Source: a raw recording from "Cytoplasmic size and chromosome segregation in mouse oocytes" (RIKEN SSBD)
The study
The authors artificially halve or double the cytoplasm of mouse oocytes, film controls alongside, and ask whether cytoplasmic size affects the spindle, the chromosomes and the control of anaphase in meiosis I.

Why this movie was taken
It is one of many live recordings made to compare oocytes of different cytoplasmic size. Whether this oocyte is halved, doubled or control was not recorded. Left panel: confocal fluorescence, a maximum projection of 11 planes 4 µm apart, so depth is lost. No markers are named: green (EGFP channel) is probably spindle microtubules and magenta (mCherry channel) probably chromosomes, both inferred. Right panel: transmitted light, middle plane only. Each panel is 53 µm wide, 0.119 µm per pixel. 200 frames, about 5.04 min apart, 0 to 1003 min; the stage at the first frame is not recorded. 23 frames are missing and black. Whole-field jumps are probably the microscope re-centring. Images are smoothed (gamma 0.8), with one fixed contrast per channel for this movie, so a weak channel can show mostly background; bleaching is uncorrected. It was not chosen for its content and may be uneventful.

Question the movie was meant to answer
How do the spindle and chromosomes behave over time in this oocyte, and, compared with other recordings, does that depend on cytoplasmic size?

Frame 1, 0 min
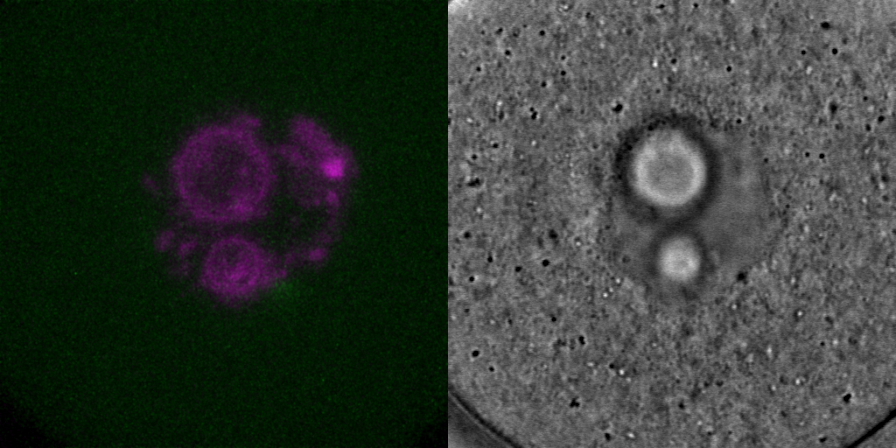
This is a fully grown mouse oocyte, probably arrested in meiotic prophase I. Its large nucleus, the germinal vesicle, holds paired homologous chromosomes, while the cytoplasm holds the tubulin and acentriolar microtubule-organising centres (MTOCs) that will build a spindle without centrosomes. In mouse oocytes, Cdk1 activation breaks down this nucleus. MTOCs and chromatin then assemble the spindle, which over hours becomes bipolar, aligns the bivalents and moves to the cortex. Once the checkpoint releases APC/C, homologues separate and a polar body is extruded. The experiment asks whether cytoplasmic volume, through the supply or dilution of these components, changes that course.

Meiosis has not visibly resumed: the germinal vesicle, about 20 µm across, still excludes granular cytoplasm and contains two intact nucleoli of unequal size. Chromatin, inferred from the mCherry signal, coats both as rims and extends in uncondensed patches near the nuclear periphery, with one compact bright focus that may be heterochromatin. There is no spindle; the EGFP signal is diffuse and weak, except for a faint patch beside the smaller nucleolus at the nuclear edge, possibly a perinuclear MTOC. The visible cortical arcs suggest a diameter near 70 µm, roughly that of an unmanipulated oocyte, but this cannot identify the treatment.

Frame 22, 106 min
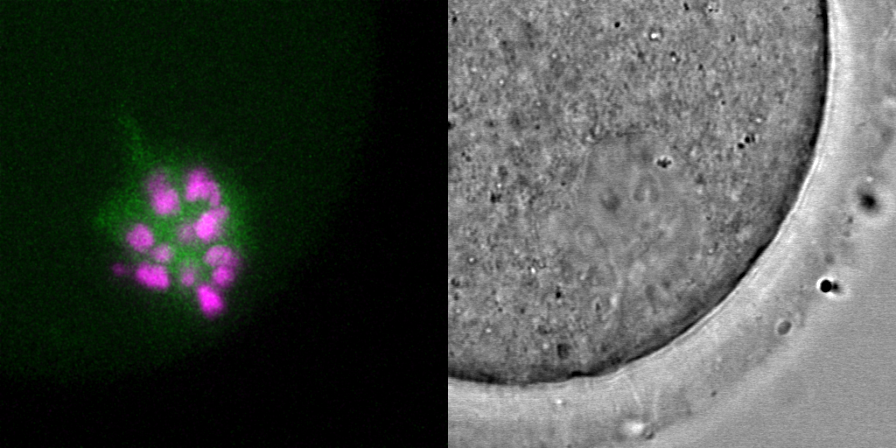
The oocyte has resumed meiosis and is assembling its first spindle. The nucleus and both nucleoli are still sharply outlined at 40 min but no longer visible at 45 min, so envelope breakdown falls between them; chromatin still marks one nucleolar rim at 45 min. Chromatin then leaves that rim, condenses and contracts from a roughly 22 µm territory to about 14 µm by 71 min. Rising Cdk1 activity probably drives both changes.

Microtubules, inferred from EGFP, follow: faint beside the chromosomes at 71 min, they form a wedge by 91 min and now fill a granule-poor zone. The chromosomes have individualised into compact bodies, probably bivalents, scattered around this mass; overlap in projection prevents counting. A microtubule process reaches inward from the cluster, but two poles are not apparent, so this looks like early, pre-bipolar assembly.

Much of the shift toward the cortex came before breakdown: the nucleus's centre went from about 34 to 19 µm from the visible cortex by 40 min, and the chromosome cluster now lies about 11 µm away. Lost depth or oocyte rotation could mimic this movement. The possible MTOC noted at 0 min stays at the nuclear edge for about 10 min and then fades, leaving its identity open.

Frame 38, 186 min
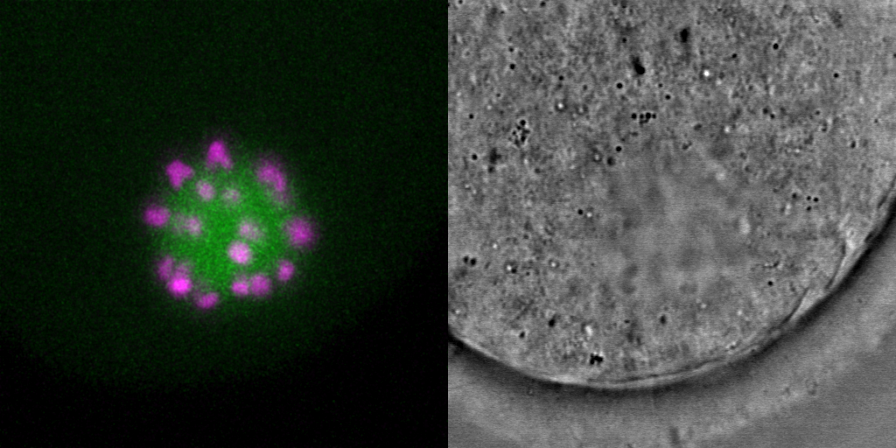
The oocyte has expanded its microtubule mass into a rounded ball and is holding its chromosomes mainly around it. This is probably early prometaphase: in other mouse oocytes, microtubules growing from MTOCs and around chromatin form an apolar ball, and chromosomes move to its surface before a bipolar spindle forms. Here the chromosomes spread from about 15–18 µm to nearly 20 µm across, mostly by 146 min, and then only rearrange slightly. Inferred microtubule signal strengthens over the same period, and the inward process is gone by 131 min.

Bivalents that appear inside the ring probably lie on the ball's near or far face. A bipolar spindle viewed end-on could look similar in this projection, so bipolarity remains untested. Some peripheral bivalents look bent or V-shaped at 186 min, possibly from microtubule forces. The granule-poor zone persists around the assembly, suggesting that it excludes larger organelles. The approach to the cortex does not continue: the assembly's centre moves back from about 11 to 16 µm from the nearest cortex by 131 min and stays near there to at least 146 min, so this was not lasting migration, although rotation could mimic either move. No homologue separation is visible.

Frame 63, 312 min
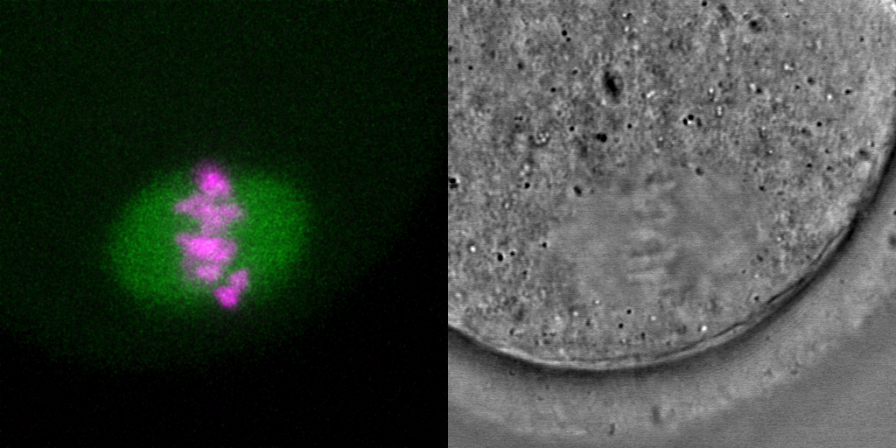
The oocyte has turned its microtubule ball into a bipolar spindle and is gathering its bivalents at the equator, about 4.5 h after envelope breakdown. The ball stays rounded through 237 min, begins to lengthen at about 242–247 min and reaches 24–26 µm by 252–257 min while bivalents remain scattered along it. This order favours true elongation over an already organised spindle tipping into view, and so supports the earlier apolar-ball reading. In other mouse oocytes, the kinesin-5 KIF11 drives this step by sliding antiparallel microtubules, sorting them into two poles (PMC12457643).

Congression follows: bivalents still span about 14 µm of the spindle axis at 272 min, gather into a band about 8 µm thick by 282 min, loosen to about 10 µm near 300 min, and now make a plate about 7–8 µm thick across a spindle roughly 24 µm long. Several look stretched along the spindle axis, also visible as striations in transmitted light, so homologues are probably being pulled toward opposite poles.

The spindle axis also turned between 267 and 282 min, just as the band appeared, so part of the narrowing may be a belt of bivalents coming edge-on, and the whole oocyte could have rotated. The spindle lies roughly parallel to the nearest cortex, without clear migration. A pair of bodies at the plate's edge remains slightly offset, and homologues have not separated.

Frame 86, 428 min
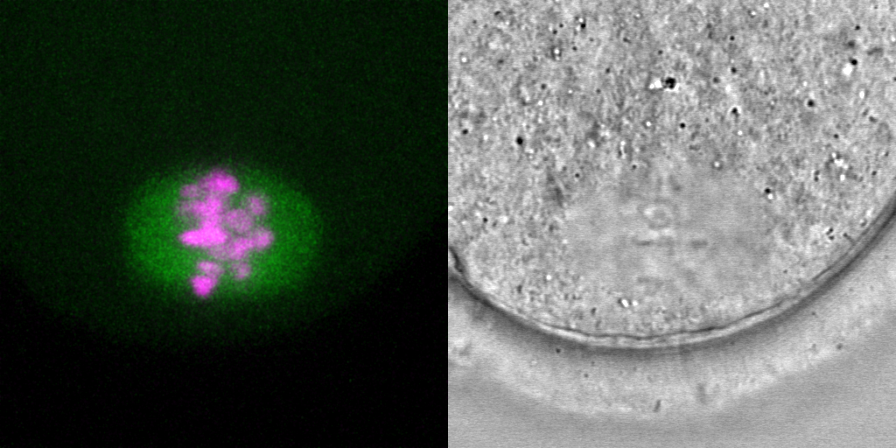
The oocyte is holding metaphase I, with its bivalents under tension at the equator and anaphase apparently withheld. From 312 to 408 min the spindle stays about 24 µm long, and transmitted-light striations still run pole to pole, as expected if chiasmata resist the pull on homologous kinetochores. The offset pair moves closer to the plate by 333 min. The chromosome band widens briefly to about 10 µm at 343 min and is compact again, 6–7 µm, from 352 to 393 min. In other mouse oocytes, this long phase allows kinetochore–microtubule attachments to mature before APC/C is fully active.

Between 408 and 428 min the chromosomes spread from a compact band into a gapped, ring-like group about 10 µm wide. The spindle looks only slightly shorter and the clusters are unequal and still connected, so a plate tilting toward the viewer is more likely than anaphase; lost alignment or early homologue separation remains possible.

The spindle's side has neared the cortex only slightly, from about 6.5 to 5.5 µm, mostly by 373 min. With neither pole leading, this could be slow drift or oocyte rotation rather than migration.

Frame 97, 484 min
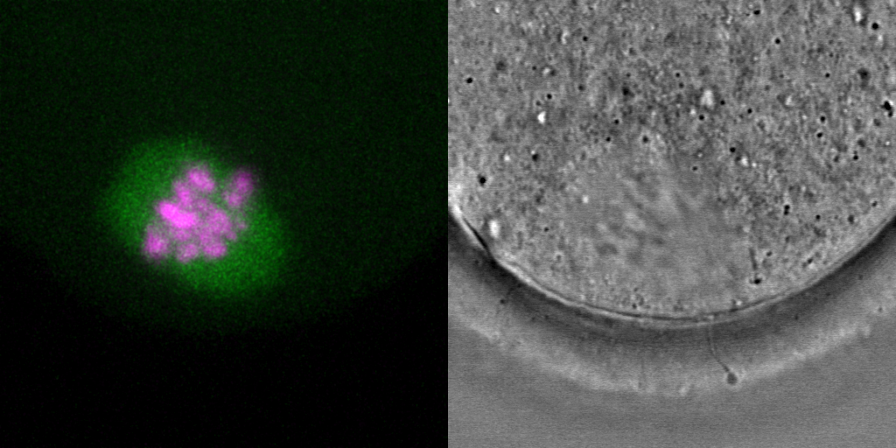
The oocyte is still in meiosis I with no sign of anaphase, about 7.3 h after envelope breakdown. The chromosomes keep rearranging, but in 56 min they form no two groups that move progressively apart, and the spindle shows no lasting elongation, which argues against the early homologue separation considered at 428 min.

The tilted-plate explanation gains support. The chromosome group looks broadest, nearly 11 µm, at 443–448 min, just when the spindle looks shortest, about 21–22 µm; it narrows to 8–9 µm by 468 min as the spindle recovers to about 23 µm. A 24 µm spindle with a compact plate, tipped some 25–40° out of the image plane, would give both values. Short bodies scattered through the middle in transmitted light fit bivalents seen obliquely. Some loosening through unequal pulling cannot be excluded, but nothing here requires it.

The spindle also turns within the image plane, mostly between 474 and 484 min, bringing one pole within a few micrometres of the cortex. The cluster shifts little around the cell, favouring local spindle rotation over whole-oocyte rotation. In other mouse oocytes, actin moves one pole to the cortex; whether this is lasting migration is unclear.

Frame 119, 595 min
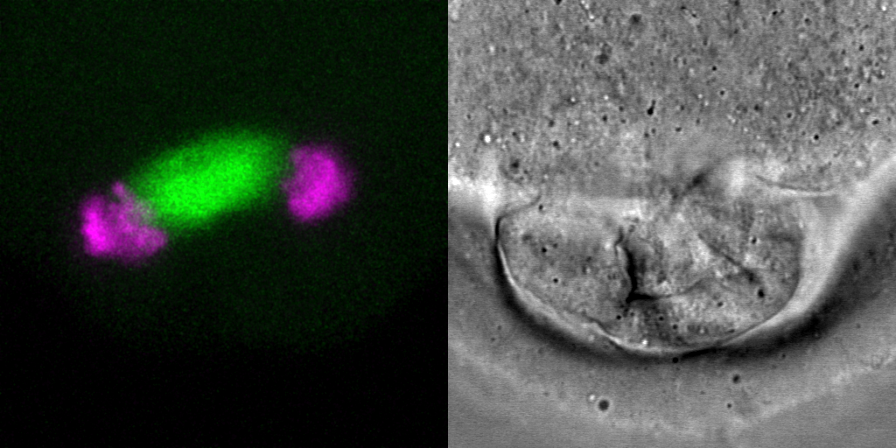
The oocyte has gone through anaphase I and is dividing, about 9 h after envelope breakdown. From about 504 to 554 min the spindle points toward the viewer, spreading roughly 20 separate bodies across a disc up to 14–15 µm wide, close to the 20 bivalents expected in mouse. Its flank lies only 2–3 µm from the nearest cortex, so it is roughly parallel to that surface rather than pole-first.

At 559 min the bodies are smaller and more numerous, consistent with homologues just separating; APC/C-driven separase probably cleaved arm cohesin around then. By 570 min two chromosome masses are clear, and one overlaps a new cortical bulge. Their projected spacing grows from about 8 to 24 µm by 595 min, partly perhaps through reorientation. Microtubule signal concentrates between them, suggesting a compact central spindle.

The cortex answers both chromosome sets: a second lobe, clear by 580 min, rises beneath the other set, and the two join into a folded protrusion about 36 µm wide. In meiosis II, too, anaphase chromosomes raise two protrusions before the spindle rotates (PMC6168559). This is an unusually large prospective polar body, but abscission is not shown, and the spindle lies obliquely along its base.

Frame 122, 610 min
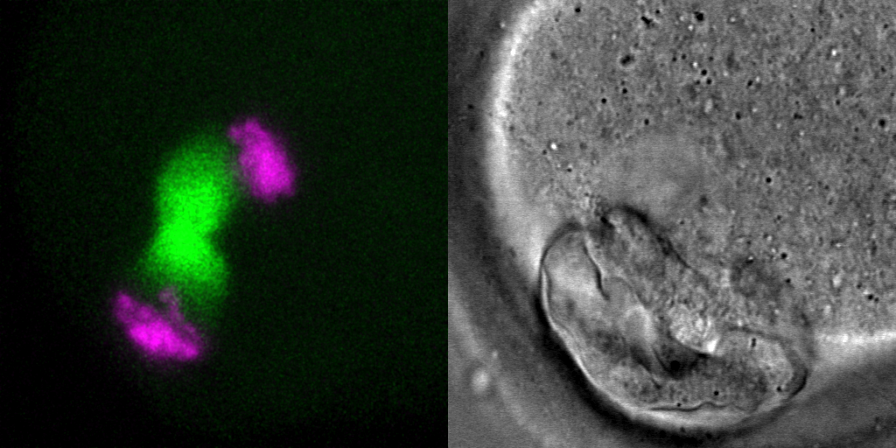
The oocyte is dividing between the two homologue sets: its furrow is probably now squeezing the central spindle. The chromosome masses stay about 24 µm apart throughout, so most separation was over by 595 min, and what changes is orientation. The spindle turns by about 45° in 15 min, from nearly parallel to the protrusion's base to roughly perpendicular. The set that first overlapped the bulge swings away into the oocyte's granule-poor cytoplasm, and the opposite set is carried into the protrusion. The protrusion's base tilts the other way over these frames, so in-plane tumbling of the oocyte cannot explain the turn, though tipping in depth could contribute. In mouse eggs at meiosis II, furrow ingression and attraction of chromosomes to the cortex drive a similar rotation (PMC8448345).

Microtubules thicken centrally by 605 min and form an hourglass by 610 min, brightest at a waist lying near the protrusion's base. In other cells, RhoA-driven actomyosin contraction at the furrow compacts antiparallel microtubules into a midbody; this probably is that stage beginning. Abscission is not visible.

Both sets flatten into plates, and the outer one keeps a small extension toward the midzone, probably a trailing chromosome arm. The protrusion remains large and folded.

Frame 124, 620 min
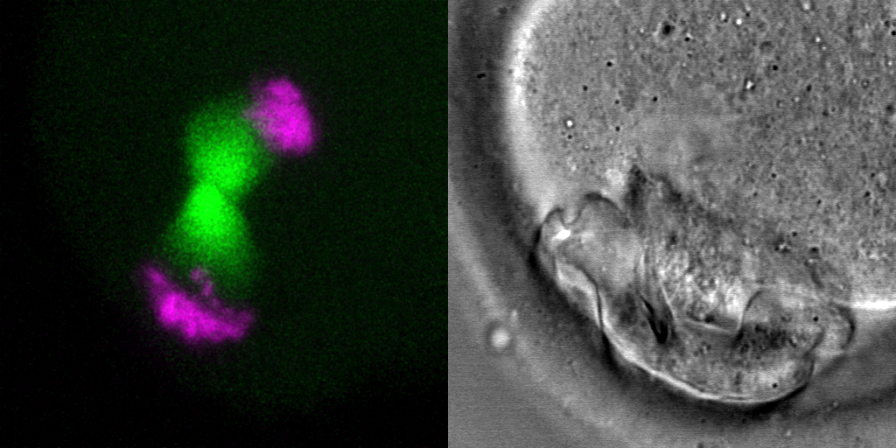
The oocyte is continuing cytokinesis, and the furrow probably pinches the central spindle further, although microtubules still run unbroken across it. The microtubule waist narrows from roughly 6–7 to 5 µm and lies at the protrusion's base, where an ingressing furrow should be. Signal stays brightest just on the polar-body side of the waist, perhaps where antiparallel microtubules are being bundled, and it fans outward from there. This supports the midbody-forming reading at 610 min, but the bridge is still too broad for a finished midbody, and there is no abscission.

The chromosome sets are about 25 µm apart, at most slightly farther than before, so segregation is essentially complete. The outer set becomes a broader, shallow crescent, and its trailing piece still points toward the midzone, now as a faint beaded thread. It is probably a lagging arm, though a separate chromatid is possible.

The protrusion develops small lobes at both edges, suggesting uneven cortical contraction or blebbing, though a change in focal plane could contribute.

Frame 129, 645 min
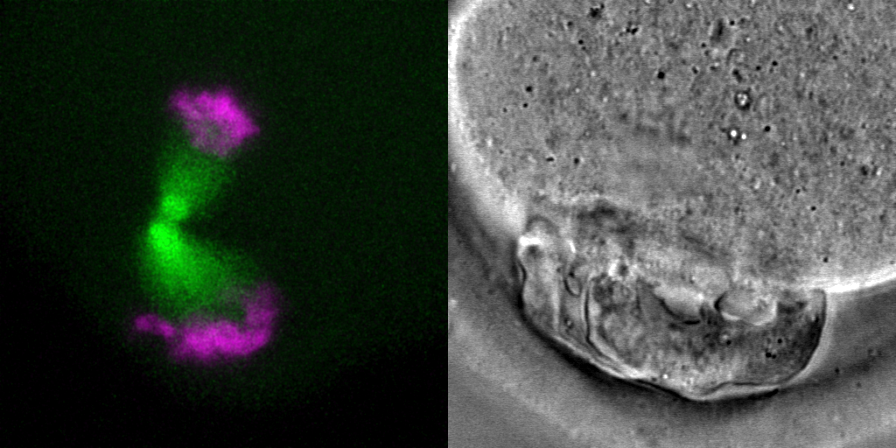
The oocyte is turning its central spindle into a midbody as the furrow probably closes around it, but cytokinesis is unfinished. The microtubule waist at the protrusion's base narrows from about 5 to 3 µm, mostly after 640 min, and by 630 min a dimmer line crosses it between two bright, compact lobes. In other dividing cells, such a gap marks dense antiparallel overlap packed with proteins such as PRC1; partial loss of overlap could look similar. Faint signal still connects the lobes, so abscission is not shown.

The bridge kinks while the chromosome sets stay about 25 µm apart, suggesting uneven constriction or rotation of the two compartments. The outer set spreads into a curved arc about 15–17 µm wide. Its trailing thread dims at 635 min, but by 640–645 min a hooked strand rises from the arc's edge into the nearby microtubules, so some chromatin still lags. It may be the same arm seen from another angle. None reaches the waist, so it is unlikely to block the closing bridge. The inner set becomes more ring-like, perhaps by tilting.

A lobe at the protrusion's edge rounds up at 625 min and then disappears, supporting transient blebbing.

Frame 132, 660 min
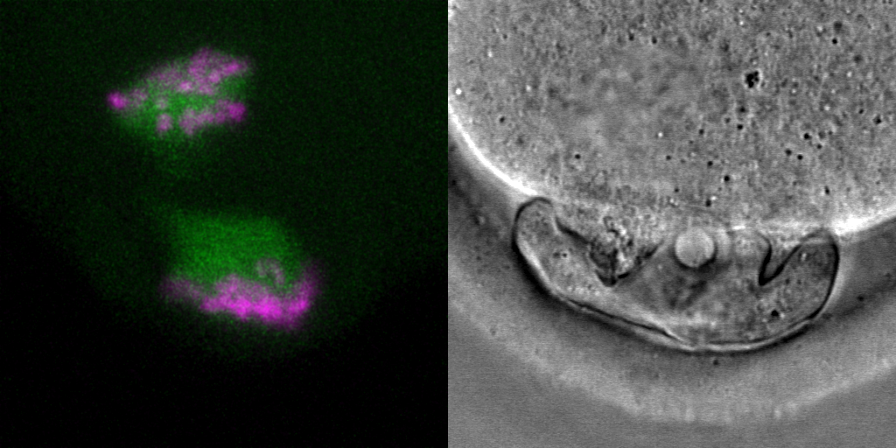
The oocyte is dismantling its first-division midzone and probably beginning its second meiotic spindle. Microtubule signal at the waist falls sharply by 650 min, when only tapered tips meet, then fades mainly from the oocyte side, leaving a gap of several micrometres. Because signal persists near both chromosome sets, this is probably microtubule depolymerisation rather than bleaching alone. A membrane bridge too fine to see could remain, so abscission is not shown.

The retained chromosomes spread from about 11 to 17 µm and resolve into separate bodies in roughly two rows, with microtubules now among them. They stay condensed, with no nucleus re-forming. In other mouse oocytes, Cdk1 activity recovers without an intervening interphase and drives meiosis II assembly. Bipolarity is not yet evident.

The polar-body set remains a dense crescent beside a broad microtubule block. The protrusion stays about 38 µm wide, with sharper folds at its base, possibly from cortical contraction, and a round vesicle-like body there of unknown nature.

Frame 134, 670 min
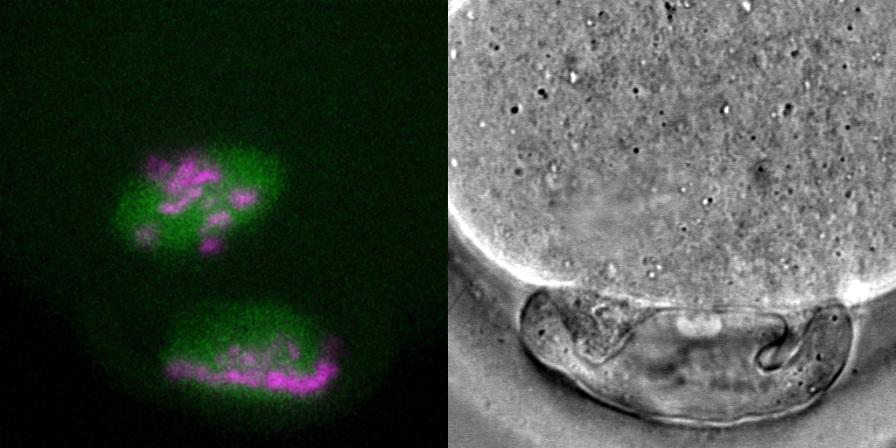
The oocyte is organising its second meiotic spindle around the chromosomes it kept. Within 5 min, microtubules expand from a mass about 15 µm across into a smooth ellipse, now roughly 21 by 11 µm, so a bipolar axis is probably emerging, with no interphase. The poles are still broad and the chromosomes unaligned: one clump lies on the inner side while several separate bodies sit along the polar-body side. This looks like prometaphase II, as kinetochores are captured. The spindle lies obliquely and its centre ends about 3 µm nearer the polar body, through drift, tilt or cortical attraction.

In the polar body, the last microtubule taper toward the oocyte disappears and the block becomes a dome, with signal now also outside the chromosome sheet. Its microtubules are probably reorganising around chromatin rather than simply disassembling.

A distinct line now spans the protrusion's base, supporting a nearly complete membrane partition, though abscission remains unproven. The folds persist, one curling into a hook, and the vesicle-like body now appears double.

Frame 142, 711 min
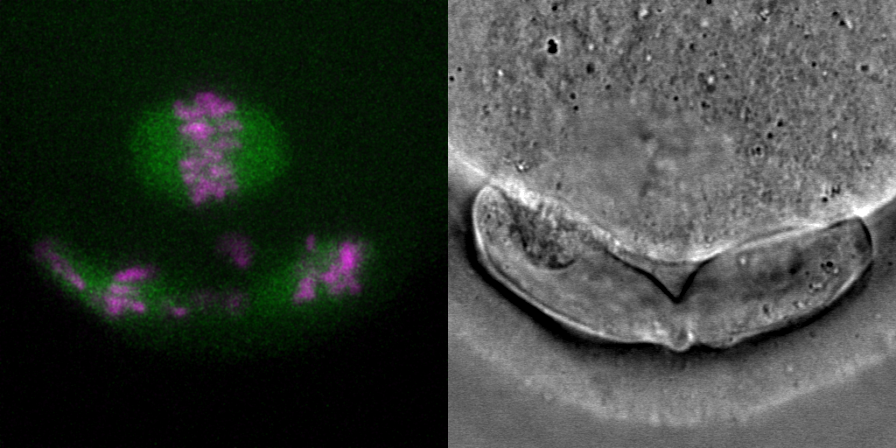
The oocyte has reached a metaphase II-like state while its polar body attempts a division of its own. The oocyte's chromosomes are still scattered at 685 min, but by 706 min they form a plate about 7 µm thick across a symmetric, barrel-shaped spindle about 19 µm long. They were therefore captured and aligned within about 20 min, and the plate is still there now. The spindle lies roughly parallel to the partition and no closer to it, so the approach noted at 670 min did not continue. In other mouse eggs, Emi2 restrains APC/C at this stage until fertilisation.

The polar-body set spreads by 685 min and then splits into two main clusters about 24 µm apart, with several stragglers between. Furrows indent both its faces at 706 min, but by 711 min the outer one has relaxed to a small bleb. This resembles a poorly ordered second division, perhaps with residual Cdk1 or RhoA activity; sister separation is unproven. One chromatin body overlaps the oocyte boundary, so which cell holds it is unclear. The V-shaped cleft strengthens evidence for a partition.

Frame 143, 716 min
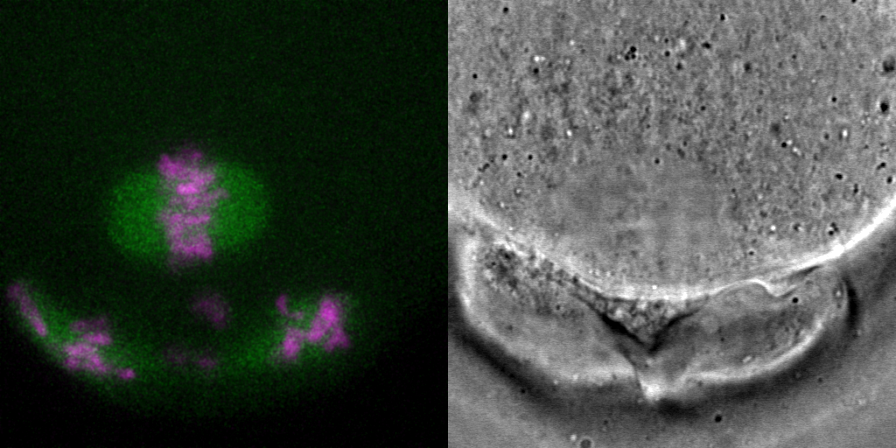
The polar body appears close to splitting in two, while the oocyte holds its metaphase II-like state. A thin line now runs from the tip of the inner cleft to a sharpened notch on the outer face, where only a small bleb stood at 711 min, so the relaxation I noted then was probably temporary. The line could be a closing furrow or a surface fold, as focus has shifted. The two main chromosome clusters sit on either side of it, about 27 µm apart, slightly more than before. Stragglers still overlap the division line and could be caught in it, as expected when chromosomes divide without an ordered anaphase.

The wedge between oocyte and polar-body lobes now looks granular, suggesting that it contains cytoplasm rather than empty perivitelline space. The chromatin body of uncertain ownership overlaps it, so the wedge may be a third, small compartment, though projection prevents proof.

The oocyte's spindle and plate are unchanged, consistent with arrest.

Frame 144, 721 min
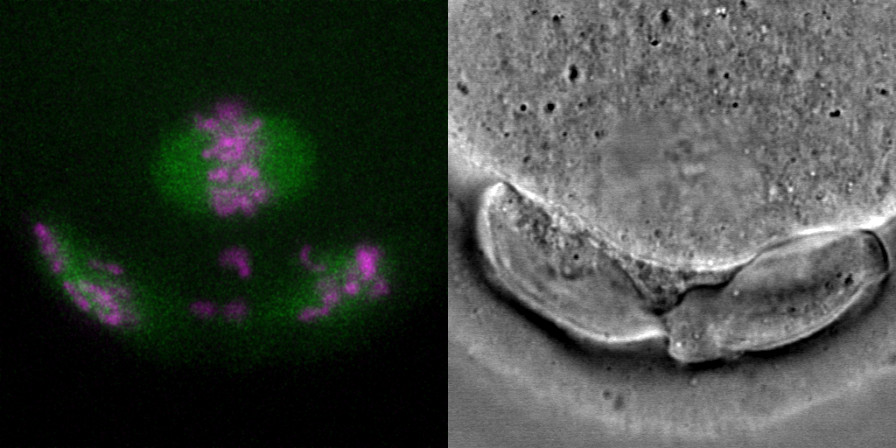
The polar body is probably close to completing its split, with the two lobes now sharply outlined. Between the granular wedge and the outer notch, the connecting neck shortens from about 5 to 3 µm, and a small bleb bulges from one lobe at the notch, as local cortical contraction could cause. A sharper focus contributes to this clarity, and no abscission is shown.

The chromatin clusters move apart from about 27 to 31 µm. Both move outward relative to the stragglers, so a tilt in projection is not the only explanation. Two straggling bodies now lie on or beside the cleft, where they could become trapped or be shared unequally, so this division still looks disordered.

The body of uncertain ownership now overlaps the oocyte boundary more than the wedge, weakening its assignment to a third compartment.

The oocyte keeps its spindle about 19 µm long, with chromosomes still in a plate. Its centre lies 2–3 µm farther from the partition, through drift or rotation, with no sign of anaphase II.

